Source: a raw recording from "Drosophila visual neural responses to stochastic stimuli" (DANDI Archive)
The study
The authors alter ion channel expression in single neuron types of the fly's motion-detection circuit and ask how the timing of excitatory and inhibitory inputs relates to the speed tuning of motion detection. Mi1 is an excitatory medulla input to T4, a direction-selective cell type for light edges.

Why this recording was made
It is one of a set of Mi1 recordings during visual stimulation, from flies overexpressing the potassium channel slowpoke in Mi1 and from control flies. This one is a living female slowpoke-overexpression fly (Mi1_GC6f_slo). One panel shows two-photon fluorescence (930 nm excitation) of GCaMP6f in Mi1 neurons in the optic lobe, brighter when calcium rises. The clip is an excerpt of 780 of 11576 raw frames, 4 averaged per movie frame: 195 frames, about 0.31 s apart, 0 to 59.69 s, assuming 13 Hz (a header says 3 Hz, taken to be an error). The stimulus shown and its times are not stored. Stripes or uniform flicker are probably stray stimulus light. Frames appear already motion-corrected, so jumps or black margins are possible; 1 px smoothing, fixed contrast, enlarged 2x; scale not recorded; orientation may be rotated or mirrored. The clip was not chosen for its content and may be uneventful.

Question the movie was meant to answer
Does Mi1 fluorescence change over the minute, and if so where, when and how fast?

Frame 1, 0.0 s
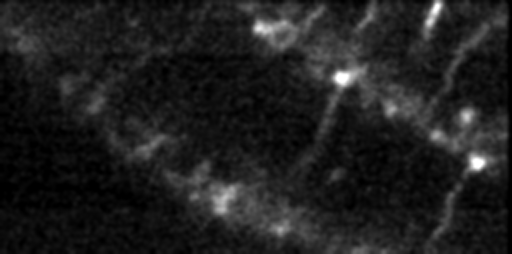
Mi1 neurons carry light-increment signals through the columns of the fly's medulla. From other work, light reduces the glutamatergic inhibition Mi1 receives from L1, so Mi1 depolarises, calcium enters through voltage-gated channels, and acetylcholine is released onto T4 dendrites in layer M10. Each Mi1 runs a single neurite down its column and arborises in layers M1, M5 and M9/10. Here GCaMP6f shows two bands of arbors, with thin neurites crossing the dim layer between them; two of these neurites join bright swellings in one band. The bands are probably two of those arbor layers, but which ones cannot be settled from this view.

This fly overexpresses slowpoke, a BK potassium channel opened by depolarisation and calcium together. Extra slowpoke should hasten repolarisation and could shorten or shrink Mi1's calcium responses, shifting the timing of excitation reaching T4; testing that needs the control flies.

At this moment GCaMP6f is brightest in a few compact swellings and a short neurite segment, and weaker in the surrounding arbors. That could mean higher calcium, but also thicker processes, more indicator or better focus, so this frame gives only a baseline. Activity must appear as change over time, for which about 0.3 s sampling blurs fast kinetics.

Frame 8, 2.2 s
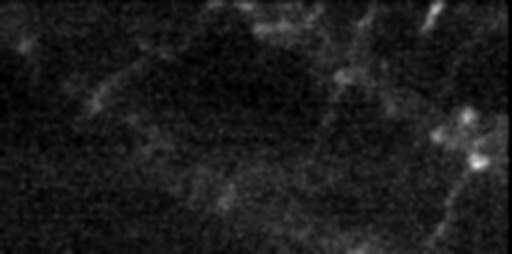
Mi1 neurons in both arbor bands lose GCaMP6f signal over these two seconds, most simply because calcium falls in many columns at once. The central swelling drops to under half of its starting signal, the edge cluster and opposite-band arbors to about half. The fall is interrupted by recoveries shared by many arbors near 0.6 and 1.8 s, so it is not one smooth relaxation. Repeated changes in light over these columns would drive such a pattern, with GCaMP6f releasing calcium each time the cells repolarise.

The loss is uneven: the swelling nearest the field's edge keeps about four fifths of its signal, and a faint process at the far end of the opposite band becomes clearer, so neighbouring columns probably see different light. The thin neurites that seem to vanish lie close to the background, where a modest calcium fall is enough to hide them.

The brighter arbors fade in place and keep their outlines, so a shift in depth is not needed to explain the change, although a small one cannot be excluded. Nothing here shows an effect of extra slowpoke.

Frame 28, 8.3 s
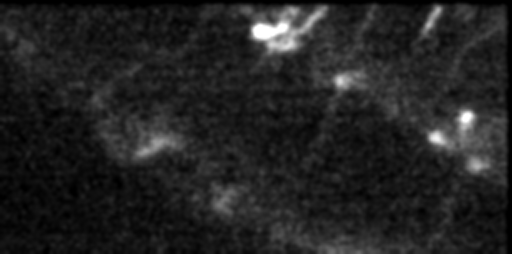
Mi1 neurons in both bands probably undergo a real calcium rise at the end of this interval. After a brief shared gain at 2.8 s the arbors stay low from 3.4 to about 7 s. From 7.4 s the edge cluster brightens about threefold by 8.3 s, keeping its two-lobed outline and attached neurite. The same shape with much more GCaMP6f signal fits calcium entry.

The rise is shared rather than confined to a few cells. The central swelling and all three far-end swellings gain two- to nearly threefold over their 6.8 s level, and an arbor in the opposite band gains about fourfold. That opposite-band arbor may be another layer of a responding cell, since depolarisation should raise calcium throughout one Mi1.

Regular horizontal stripes fill the background from 3.4 to about 8 s, with almost constant overall brightness, and replace the irregular bands seen before. They probably mark a steady phase of the stimulus. The arbors go quiet early in this phase, but their rise begins before the stripes end, so a light increment to the whole eye at the end of the phase cannot have started it. Extra slowpoke has evidently not abolished Mi1 responses.

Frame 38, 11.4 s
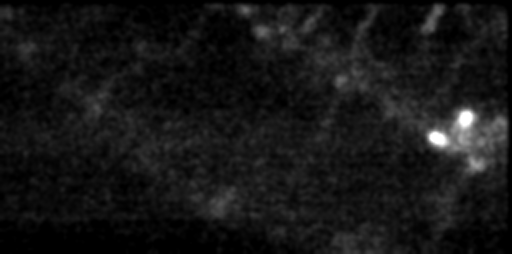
Mi1 columns lose their shared calcium signal at different times as the stray light changes from regular stripes to irregular bands. The central swelling and its neurite peak together at 8.6 s. The edge cluster stays near display saturation until 9.2 s, steps down by 10.2 s while keeping its lobed outline, holds a lower level to 10.8 s and nearly vanishes by 11.4 s with the central swelling and most opposite-band arbors. Calcium extrusion and GCaMP6f unbinding after depolarisation ends could produce such steps.

Two far-end swellings stay high throughout: they reach a plateau by 9.2 s, about three times their level before the rise, and keep most of it to 11.4 s. The third peaks at about 10.2 s. Their outlines do not change as the other columns dim, so this is a longer-lasting signal in those cells rather than a gain traded for loss elsewhere. Columns viewing different parts of an irregular stimulus would diverge in this way, though what each one sees is unknown.

Because the time courses differ from column to column and the light is not recorded, the decay cannot be used to judge slowpoke's effect.

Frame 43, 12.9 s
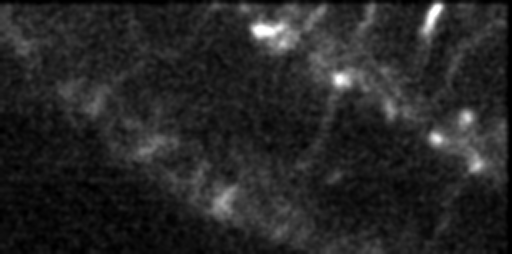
Mi1 cells across both bands brighten again, ending in a shared jump at 12.9 s that probably reflects calcium entry during irregular stimulation. The central swelling recovers first, at 12.0 s, dips at 12.6 s and doubles within the next sample. The edge cluster climbs from 12.0 s and reaches about three times its 11.4 s signal by 12.9 s. The central neurite, the short neurite above the far end and several opposite-band arbors brighten in that same sample, all in the places they held before. The background also brightens at 12.9 s, but too little to account for the gain in the arbors, so a light increment reaching many columns together is a reasonable cause.

The far-end cells follow another course. The two swellings that had held a plateau decline in steps by about a third, and the third swelling peaks at 12.0 s with its neurite before dimming. Their decline starts before the jump and is spread over the whole interval, so it does not mirror the gain elsewhere as a tilt in depth would require.

Columns with different receptive fields could behave like this. Without stimulus times, neither the size of Mi1's depolarisation nor slowpoke's effect can be isolated.

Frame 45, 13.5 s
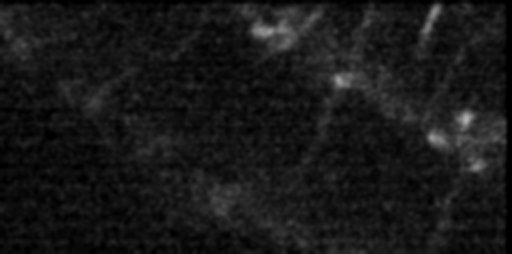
Mi1 arbors in both bands dim together over 0.6 s, a clear shared fall that is probably calcium leaving the cytoplasm as many cells repolarise. The edge cluster loses almost half its signal by 13.2 s and changes little afterwards. The central swelling dims in two steps but keeps its place and neurite, and the opposite band fades in both steps. The far-end swellings dim too, by about a fifth to two fifths.

This is fast enough for GCaMP6f to release calcium while pumps clear it. The fall coincides with the background changing from irregular bands to regular stripes, complete by 13.5 s, much as the arbors had become quiet when stripes began at 3.4 s. The end of an irregular stimulus phase is therefore a likely common cause. Loss of stray light alone would not dim bright arbors more than their surroundings.

A thin opposite-band process becomes easier to see as its neighbours darken, but it keeps the position seen earlier and need not mean a change of focus. The decay still cannot reveal slowpoke's effect without matched controls.

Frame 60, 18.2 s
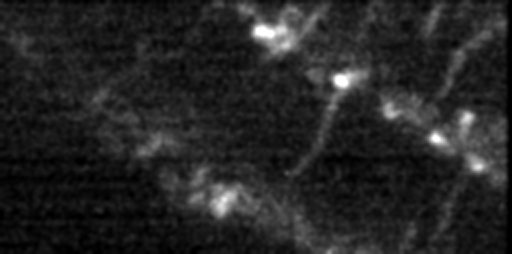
Mi1 arbors in both bands brighten together between 17.2 and 18.2 s, a widespread rise that is probably a real calcium increase. Before it the tissue does slip in depth: at 14.2 s the edge cluster and far-end arbors turn diffuse and unfamiliar processes appear, then the earlier layout returns by 14.8 s. The arbors stay low to 16.9 s, apart from small fluctuations in the central swelling.

The central swelling starts first, at 17.2 s, and more than doubles by 18.2 s together with its neurite and an opposite-band arbor. That grouping fits one Mi1 cell, whose layers should gain calcium together. The edge cluster doubles, and all three far-end swellings approach or exceed twice their low level. The column beside them brightens with its curved neurite, also as one cell would. The arbor just next to the central swelling gains much less, so not every column responds.

Regular stripes last from 13.5 to about 17.9 s. As at 7.4 s, about ten seconds earlier, the rise begins while stripes are still present, so it does not wait for the change to irregular light. What drives it is unknown, and slowpoke's effect remains untestable here.

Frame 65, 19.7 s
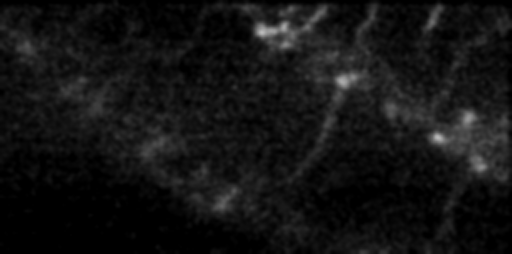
Mi1 arbors in both bands reach a shared GCaMP6f peak at 18.5 s and then lose signal in jerks, probably as calcium follows an irregular light input. The edge cluster, central swelling, central neurite and the curved far-end neurite are brightest together at 18.5 s. Most dim at 18.8 s, recover at 19.1 s across both bands, and drop at 19.4 and 19.7 s. By 19.7 s the edge cluster and central swelling have lost about half their peak, the far-end swellings nearer two fifths.

The background changed from regular stripes to irregular bands at about 18.2 s, so the cells were probably seeing light that varied over fractions of a second. Repeated brief depolarisations would interrupt the decay that calcium pumps and indicator unbinding otherwise produce.

The neurite above the central swelling brightens at 19.1 s with the arbor beside it, then both fade; arbor and neurite rising together suggest another Mi1 cell joining in rather than new tissue entering focus. Structures stay in place throughout. The jerky time course means these steps cannot time Mi1's repolarisation or reveal faster decay from extra slowpoke.

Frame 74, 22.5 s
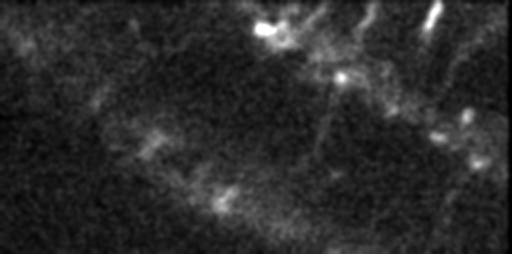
Mi1 arbors in both bands flicker, sink and then brighten together to 22.5 s, probably because calcium follows irregular light over many columns. A brief shared gain at 20.0 s is followed by a low at 20.6 s, when most arbors and the background are all at their dimmest. From 21.5 s the signal builds in steps, and at 22.5 s the edge cluster, central swelling, the arbor beside it and the opposite band all jump within one sample. The far-end swellings join, but gain less.

This second shared rise happens in place, which supports the idea that many columns can depolarise together. Unlike the rise at 17.2 s it falls within irregular stray light, and the background brightens in step with it from about 21 s. Added background is small beside the gain in the arbors, so light increments driving these ON cells are the likely link.

The short neurite above the far end reaches display saturation at 22.2 s, one sample before the edge cluster peaks. They belong to different columns, so that order says nothing about calcium spreading within a cell, nor about slowpoke.

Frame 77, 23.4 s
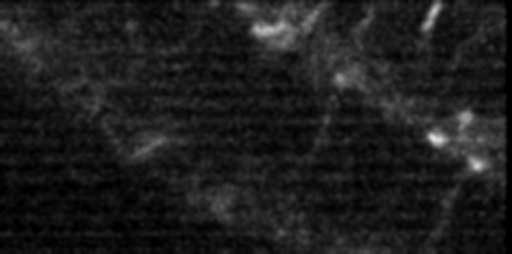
Mi1 arbors lose the shared GCaMP6f peak within about a second, probably through falling calcium, with a small change of focus at the end. The central swelling drops first, by more than a third at 22.8 s, then stays dim. The edge cluster is partly saturated at 22.5 s, which may hide an early loss, and clearly dims by 23.1 s in much the same place. Calcium extrusion as the cells repolarise could produce such decay, and the darker background from 22.8 s is too small a change to explain it.

At 23.4 s regular stripes replace the irregular bands, ten seconds after they last did so at 13.4 s. The opposite band loses much of its signal in that sample, as it did then. Two far-end swellings instead brighten while the third changes little, so these columns may see different light.

One opposite-band arbor narrows into a thin streak and the curved neurite fades at 23.4 s, a larger change of arrangement than calcium alone usually gives here, so the tissue may have shifted slightly. The staggered decay cannot show slowpoke speeding repolarisation.

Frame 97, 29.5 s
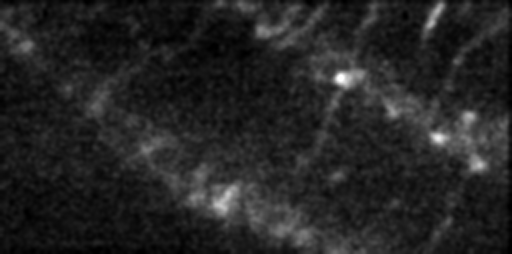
Mi1 arbors pass through a shared low and then recover cell by cell, probably a calcium fall and rise. Both bands and the far-end swellings fade to a low that lasts until about 26.2 s, under the regular stripes present from 23.4 to about 28 s. The central swelling then brightens in place from 26.8 s and about triples by 27.7 s. Its neurite rises with it, and the opposite-band arbor with the most similar time course more than doubles by 27.4 s. Near-simultaneous gain in upper arbor, neurite and lower arbor is what depolarisation of one Mi1 cell should produce.

Other columns follow separately. The edge cluster gains little. The far-end swellings nearly double at 28.6–28.9 s, just after the stray light becomes irregular, and the rest of the opposite band is most extensive at 29.5 s. The lag of these arbors therefore reflects other cells, perhaps seeing different light, and not slow spread between the layers of one cell. The central swelling stays bright to 29.5 s, with a brief dip at 28.0 s.

This is the third rise to begin late in a striped phase, after those at 7.4 and 17.2 s, roughly ten seconds apart. Slowpoke's effect on these kinetics remains untestable.

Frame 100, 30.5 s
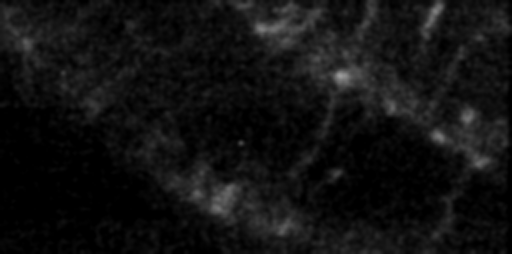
Mi1 neurons in many columns probably lose calcium over the last 0.6 s as stray light falls, as expected if a light increment ends and these ON cells repolarise. The central swelling and its neurite are strongest at 29.8 s, then dim in place at 30.2 and again at 30.5 s, ending near half. The background darkens slightly at 30.2 s and almost completely by 30.5 s. Losing that light lowers every structure but cannot explain the much larger drop in the swelling.

The loss is widely shared. One far-end swelling starts to dim at 29.8 s, and all three have fallen by a third to a half by 30.5 s. Both measured parts of the opposite band lose about two fifths to a half of their 29.5 s signal. The edge cluster, already low, is the exception and changes little, so its columns may have had nothing to lose.

Two neurites bow together at 30.5 s, probably from tissue shifting sideways during scanning. Whether the stray light reports what these columns see is unknown, and slowpoke's contribution to the decay cannot be separated.

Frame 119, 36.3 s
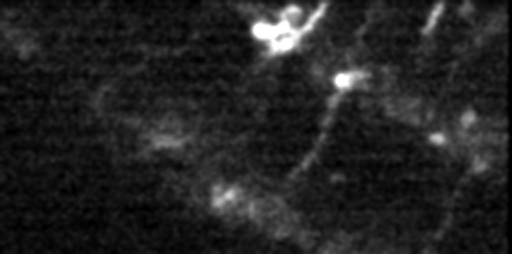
Mi1 neurons in several columns undergo one of their strongest signal rises here, probably calcium entry. As stray light returns at 30.8 s, most arbors recover within 0.3 s, including the edge cluster, far-end swellings and part of the opposite band; the third far-end swelling peaks at 32.0 s. The central swelling does not join, so columns differ. Nearly all then fade from about 32 s, and once regular stripes replace irregular light near 33.3 s they settle to a low by 35.4 s.

From 35.7 s the edge cluster and central swelling each gain about threefold within 0.9 s. Their neurites and opposite-band arbors brighten with them, and two far-end swellings gain about half or more. Gain along whole cells, with outlines unchanged, fits depolarisation opening calcium channels.

Stripes are still present throughout this rise, so it again begins late in a steady phase of the stray light, about nine seconds after the last one at 26.8 s. A regular stimulus cycle is likely. The neurite above the central swelling is clear at 31.4–33.2 s while the central one is dim, then they exchange; since each tends to follow its own arbor, this is probably one cell quieting and another becoming active.

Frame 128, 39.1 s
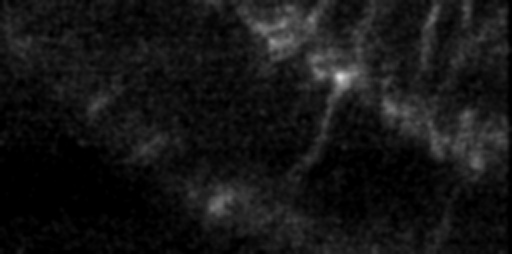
Mi1 arbors in the edge cluster and central column hold a high GCaMP6f signal for about two seconds, then lose much of it as the tissue slips in depth and the stray light changes. Parts of the cluster stay saturated through 38.2 s, hiding smaller calcium changes, while the opposite band dims by 36.9 s and partly recovers by 38.8 s. Regular stripes persist until about 38.3 s, so the plateau occurs under nearly constant overall light; in other work Mi1 responds fairly transiently to a light step, so repeated local increments are more likely than one sustained depolarisation.

The cluster dims from 38.5 s, as irregular light begins, narrows at 38.8 s, and becomes a diffuse mesh at 39.1 s as the central swelling dims. Fine arbors beside the swelling, extra neurites above the far end and textured far-end arbors emerge in that sample. This is a different arrangement of processes, as at 14.2 s, which calcium loss cannot explain.

The rise at 36.3 s showed no such change of arrangement, so this slip does not weaken its reading as calcium. How much calcium left during the slip itself cannot be judged from this frame.

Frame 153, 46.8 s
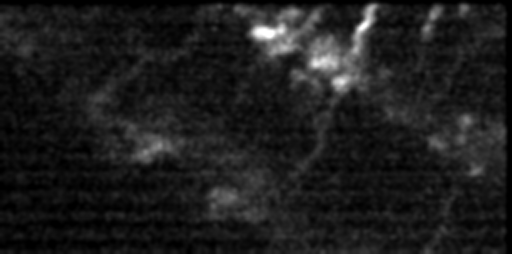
Mi1 arbors flicker down to a field-wide low near 42.8–43.1 s, then the cell beside the central swelling builds up over about 3.5 s, probably through rising calcium. The layout has mostly returned by 39.4 s, with edge cluster and central swelling still dim, so they had lost calcium as well as focus at 39.1 s. Under irregular light, different cells then brighten in turn: one far-end swelling and an opposite-band streak at 39.7 s, the column beside the far end with its curved neurite at 40.3 s, the central swelling at 40.6 s. The lows at 41.5 and 42.8 s coincide with a nearly dark background.

Regular stripes return by 43.4 s. The central swelling and an opposite-band arbor rise briefly at 44.0 s. The arbor beside the central swelling and the neurite above it then brighten together in steps to 46.8 s, in place and in close proportion, as one Mi1 cell should. The edge cluster, central swelling and its neurite and an opposite-band streak join by 46.8 s, while the far-end swellings stay low.

A rise late in the striped phase again comes about ten seconds after the last. Except perhaps for a brief rearrangement at 45.2 s, movement is not needed to explain it. Slowpoke's effect on timing remains unresolved.

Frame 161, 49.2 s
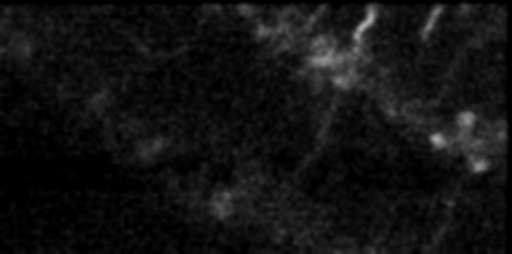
Mi1 arbors in the edge cluster lose their GCaMP6f signal over about a second and a half, probably through falling calcium, interrupted by a brief response shared across columns. The cluster is brightest at 47.1 s and dims at 48.0 and 48.3 s in place, as calcium extrusion after repolarisation could produce. The arbor beside the central swelling stays high to 48.9 s, so the columns do not quiet together.

At 48.6 s, just as regular stripes give way to irregular light, arbors in both bands brighten within one sample. The central swelling nearly doubles with its neurite, opposite-band arbors gain by up to twofold, and the short neurite above the far end brightens too. The neurite above the central swelling reaches its strongest signal. All fall back over the next two samples, so a brief depolarisation by a light increment is a natural reading; the background is not brighter overall then, so it is not added stray light.

The edge cluster barely takes part and is diffuse by 48.9 s. The far-end swellings end somewhat brighter than at 46.8 s, a modest and gradual gain that need not mean a tilt. The mixed decay cannot measure slowpoke's effect.

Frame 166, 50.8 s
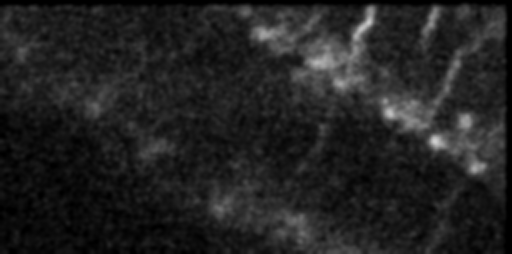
An Mi1 column between the central swelling and the far-end swellings lights up over about 1.3 s, probably because calcium rises along one cell. Its arbor is weak at 49.2 s, forms a bright spot by 49.8 s, and fills out to 50.5 s, ending about two and a half times brighter. The curved neurite that joins it brightens in close proportion, about threefold. Arbor and neurite rising together in place is what depolarisation of a single Mi1 should give, and the same pair brightened at 18.2–18.5 s and at 40.3 s. The rise is slower than one brief GCaMP6f response, so it could sum several light increments in the irregular phase that began near 48.3 s.

The neighbours follow other courses. The lowest far-end swelling peaks at 49.8–50.2 s with its neurite, the central swelling peaks at 50.5 s, and the neurite above it stays bright throughout. The edge cluster is low and begins to recover only at 50.8 s. Stray light cannot explain this, since much of the background is dark at 50.5 s.

Columns with different receptive fields would diverge in this way, and they offer no single time course from which to read slowpoke's effect.

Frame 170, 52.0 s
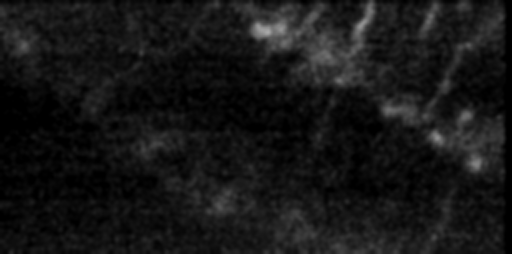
Mi1 arbors around the central column and in the column beside the far end lose GCaMP6f signal together after 51.4 s, probably a partial calcium fall as these cells repolarise. The central swelling is strongest at 51.1 s, and its neighbouring arbor and an opposite-band arbor peak at 51.4 s. By 51.7 s nearly all arbors, the far-end swellings and the neurite above the central column are dimmer in place. Calcium extrusion and indicator unbinding could act across these compartments that quickly, while the darker background, probably less stray light, explains only part of the drop.

By 52.0 s the columns diverge. The central swelling and its neighbouring arbor fade further, and the column beside the far end keeps about half its peak signal, its curved neurite falling almost in proportion to its arbor. The edge cluster and two of the far-end swellings partly recover. Arbor and neurite fading together is what a calcium fall within one cell predicts; it gives no reason to suppose that this column is leaving focus.

The light is still irregular, so each column is probably following its own input. Slowpoke's effect on the decay stays hidden.

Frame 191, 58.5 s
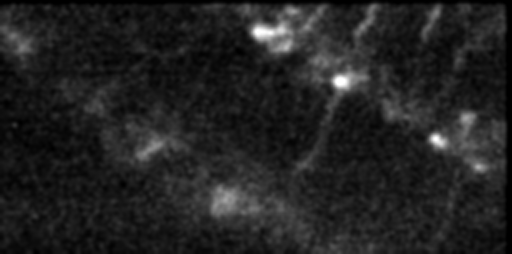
Mi1 arbors rebound, fall silent and then recover cell by cell, probably through repeated calcium rises tied to the phases of the stimulus. The rebound at 52.3 s restores the column beside the far end and its curved neurite almost to their peak, with gains in the edge cluster and far-end swellings. At 53.2 s the central swelling more than doubles its 52.6 s level, and the short neurite above the far end saturates. Irregular light ends near 53.4 s, and from 53.5 s all arbors sink to a low that lasts to about 56 s under regular stripes.

The edge cluster recovers first, from 56.3 s, and is partly saturated by 57.2 s with its neurite bright. The central swelling is then still dim but in place. It brightens from 57.5 s and nearly triples by 58.5 s together with its neurite and an opposite-band arbor, as expected if depolarisation raises calcium throughout one cell.

The edge-to-centre lag of a little over a second probably reflects separate inputs to these columns. The tissue shifts sideways by a small amount between 54.8 and 57.5 s, but that does not make one column bright before another. Both rises begin before the stripes end, near 58.3 s, again about ten seconds after the previous ones. The lag says nothing about slowpoke without stimulus times.

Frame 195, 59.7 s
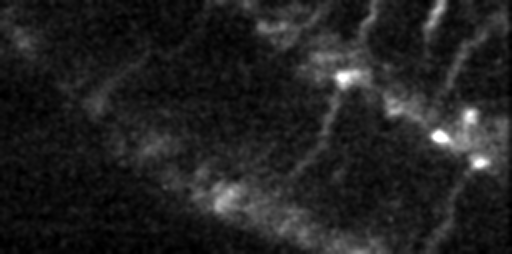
Mi1 cells in the edge cluster lose calcium signal over about a second while other columns hold or gain it, probably as each follows irregular light that began near 58.3 s. The cluster is brightest at 58.8 s, then dims stepwise to a faint outline by 59.7 s, as calcium extrusion could produce. The central swelling stays high to 59.1 s, dips at 59.4 s with its neurite, and rebounds at 59.7 s. The far-end swellings change little until they jump by about half in the last sample.

That last gain is shared by the central swelling and its neurite, both bands and the curved neurite with its arbor, while the preceding dip coincides with a darker central background. The arrangement of processes is the familiar one, so a shared light-driven rise explains this better than a tilt. Only the edge cluster does not join.

Over the minute, Mi1 fluorescence changes repeatedly, often within 0.3–1 s, and the arbors as a group fall and recover about every ten seconds in step with alternating phases of stray light. Much of this is probably calcium, interrupted by clear slips in depth at 14.2 and 39.1 s. Without the stimulus itself and matched controls, slowpoke's effect cannot be read.

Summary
Mi1 neurons carry light-increment signals down medulla columns to T4. From other work, L1 inhibits Mi1, which depolarises when light increases (PMC6079023), and Mi1 is a probably cholinergic, excitatory input to T4 (PMC5435463); slowpoke channels should hasten repolarisation. GCaMP6f shows two Mi1 arbor bands, probably different medulla layers, joined by thin neurites.

Arbors as a group rise and fall about every ten seconds. They are low early in each phase of regular striped stray light (3.4–7, 14–17, 24–26, 33–35, near 43 and 54–56 s). Some cells start to rise late in that phase (7.4, 17.2, 26.8, 35.7, about 44–47 and 56.3 s), and the arbors then flicker through about five seconds of irregular light, with shared peaks at 12.9, 18.5, 22.5 and 48.6 s. Which cells lead changes: edge cluster at 8, 36 and 57 s, far-end swellings at 9–11 s, centre at 27 s, the arbor beside it at 44–53 s, and the next column at 50–51 s. Clear slips in depth are brief, at 14.2–14.5 and 39.1–39.4 s.

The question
Mi1 fluorescence clearly changes, so the movie answers where, when and how fast for the signal, and largely for calcium. The changes are two- to fourfold, often within 0.3–1 s, with a slower build-up over about 3.5 s at 43–47 s. Four observations favour calcium over focus. Each arbor rises in proportion with its own neurite, and the central swelling also with an opposite-band arbor. Different columns follow different courses. The same processes remain in the same places in every quiet phase. Brightness can change severalfold without the rearrangement seen at 14.2 and 39.1 s. Small depth shifts may still add to individual steps. Quiet levels do not decline, so bleaching is slight. Sampling, saturation and the unknown stimulus limit kinetics; slowpoke's effect cannot be read without controls given the same stimulus.

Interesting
1. Stray light alternates between about five seconds of regular stripes and five of irregular bands, and this cycle accounts for about half the variation in the mean arbor signal. A probable cause is a stimulus alternating between steady and stochastic light. Two control flies and a second slowpoke fly show a similar alternation of stray light; in one control, arbors rise two- to threefold as irregular light begins. Within irregular phases here, arbors tend to brighten with the stray light or one sample after it. Confidence in the cycle is high, in its content low. Test by recovering stimulus timing from raw stray light and averaging responses to it.

2. Rises begin up to about three seconds before the irregular phase, in different cells on different cycles; the edge cluster preceded the central swelling by a little over a second near 57–58 s. This could be local stimulation in an otherwise steady scene, or spontaneous activity. Confidence is low. Test by mapping receptive fields and recording in darkness.

3. A small spot between the bands recurs at 0.0, 8.6, 12.9, 22.5, 29.5 and 36.3 s and is faint at 59.7 s, tending to brighten with the opposite band. It could be a mid-layer Mi1 arbor or a neurite cut across. Its recurrence is fairly certain, its identity is not. Test with a structural stack and single-cell labelling.

